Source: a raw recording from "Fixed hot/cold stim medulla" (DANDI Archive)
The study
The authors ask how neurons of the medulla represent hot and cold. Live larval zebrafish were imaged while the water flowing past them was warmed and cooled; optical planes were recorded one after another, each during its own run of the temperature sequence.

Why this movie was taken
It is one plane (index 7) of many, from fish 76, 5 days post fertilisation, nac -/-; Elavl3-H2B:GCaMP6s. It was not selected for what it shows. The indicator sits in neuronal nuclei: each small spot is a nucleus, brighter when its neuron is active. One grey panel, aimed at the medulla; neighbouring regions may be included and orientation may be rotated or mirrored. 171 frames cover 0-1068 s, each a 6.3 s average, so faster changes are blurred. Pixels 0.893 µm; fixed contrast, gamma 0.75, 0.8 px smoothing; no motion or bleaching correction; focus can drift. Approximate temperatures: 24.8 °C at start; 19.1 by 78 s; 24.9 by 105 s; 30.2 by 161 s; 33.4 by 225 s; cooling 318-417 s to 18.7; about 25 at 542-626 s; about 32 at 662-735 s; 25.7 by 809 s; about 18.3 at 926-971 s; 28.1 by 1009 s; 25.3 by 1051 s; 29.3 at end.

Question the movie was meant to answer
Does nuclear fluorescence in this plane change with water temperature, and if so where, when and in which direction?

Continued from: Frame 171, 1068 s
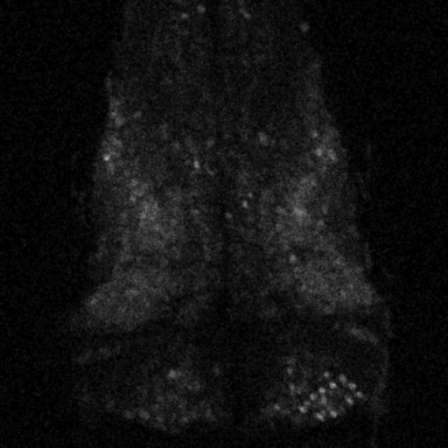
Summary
Medullary neurons are thought to receive skin temperature signals through trigeminal axons and reshape them into commands for movement. Here, two calcium surges across the whole plane dominated that circuit, with smaller temperature-linked changes around them. During the first cooling the outer corners of both granule-cell wings brightened (31-75 s), and the whole plane then dimmed on rewarming. On warming, paired clusters beside the rostral midline appeared (170-188 s), weakened as the water slipped back and returned by 213 s. The putative tectum ignited at 232 s and nearly every neuron followed by 239 s. Calcium stayed high into cooling, when the tectum even brightened, fell from about 410 s and dropped fastest on rewarming (503-540 s). The second warming repeated the sequence: midline clusters and scattered hindbrain neurons (653-704 s), tectum at 710 s, wings at 716 s and caudal columns at 722 s. Recovery began near 798 s, paused during cooling (886-925 s) as the wing corners brightened again, and ended with another fast fall on rewarming (974-1005 s). The last warming recruited midline clusters once more and no third surge.

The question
Yes, in part. Upward with warming: the paired rostral midline clusters brightened after each warm step that began from a quiet plane (170-188, 213-226, 653-704 and 1030-1043 s) and weakened when the water cooled back before a surge or at the end. Mid-hindbrain and caudal neurons joined near 32-33 °C. Arousal or refocusing could still contribute. Upward with cooling: the wing corners gained about 15-25% in both cooling ramps not hidden by a surge plateau, on both sides, while medial wings did not. Other planes, from this fish and from three others given the same sequence, also brightened during cooling, which strengthens this. Downward: the whole plane dimmed on all three rewarmings from the cold; loss of cold drive, faster calcium pumping, a dimmer indicator and drift are not separated. Both surges ignited near 32-33 °C, about 20 and 50 s after the heat was reached, and outlasted it, so they report a threshold event, not temperature moment by moment.

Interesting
1. The surges may be heat-triggered seizures or spreading depolarization. Another plane of this fish also surged in both hot periods, at about 220 and 666-672 s, so heat as the trigger is well supported in this animal. The three other fish opened showed no comparable plateau, so susceptibility is individual. I am unsure of the mechanism. Recording field potential or voltage during graded heat steps would separate the two.

2. Within this plane both surges ran from tectum to wings to caudal columns. In seizures induced by pentylenetetrazole, activity also spreads from anterior to posterior (PMC6424556). But in the other plane's second surge the caudal columns rose before the wings and tectum, so the tectum is not a fixed origin. Fast volumetric imaging would show where each surge starts.

3. Neurons at 0 s, near 25 °C, were much brighter than later at similar temperature, and faded for about 40 s. The other plane of this fish also began bright. This run ends dim, so a surge tail from a preceding run is an unlikely cause unless something happened between runs. Scan onset, handling of the water or drift could contribute; a long constant-temperature rest before imaging would test it.

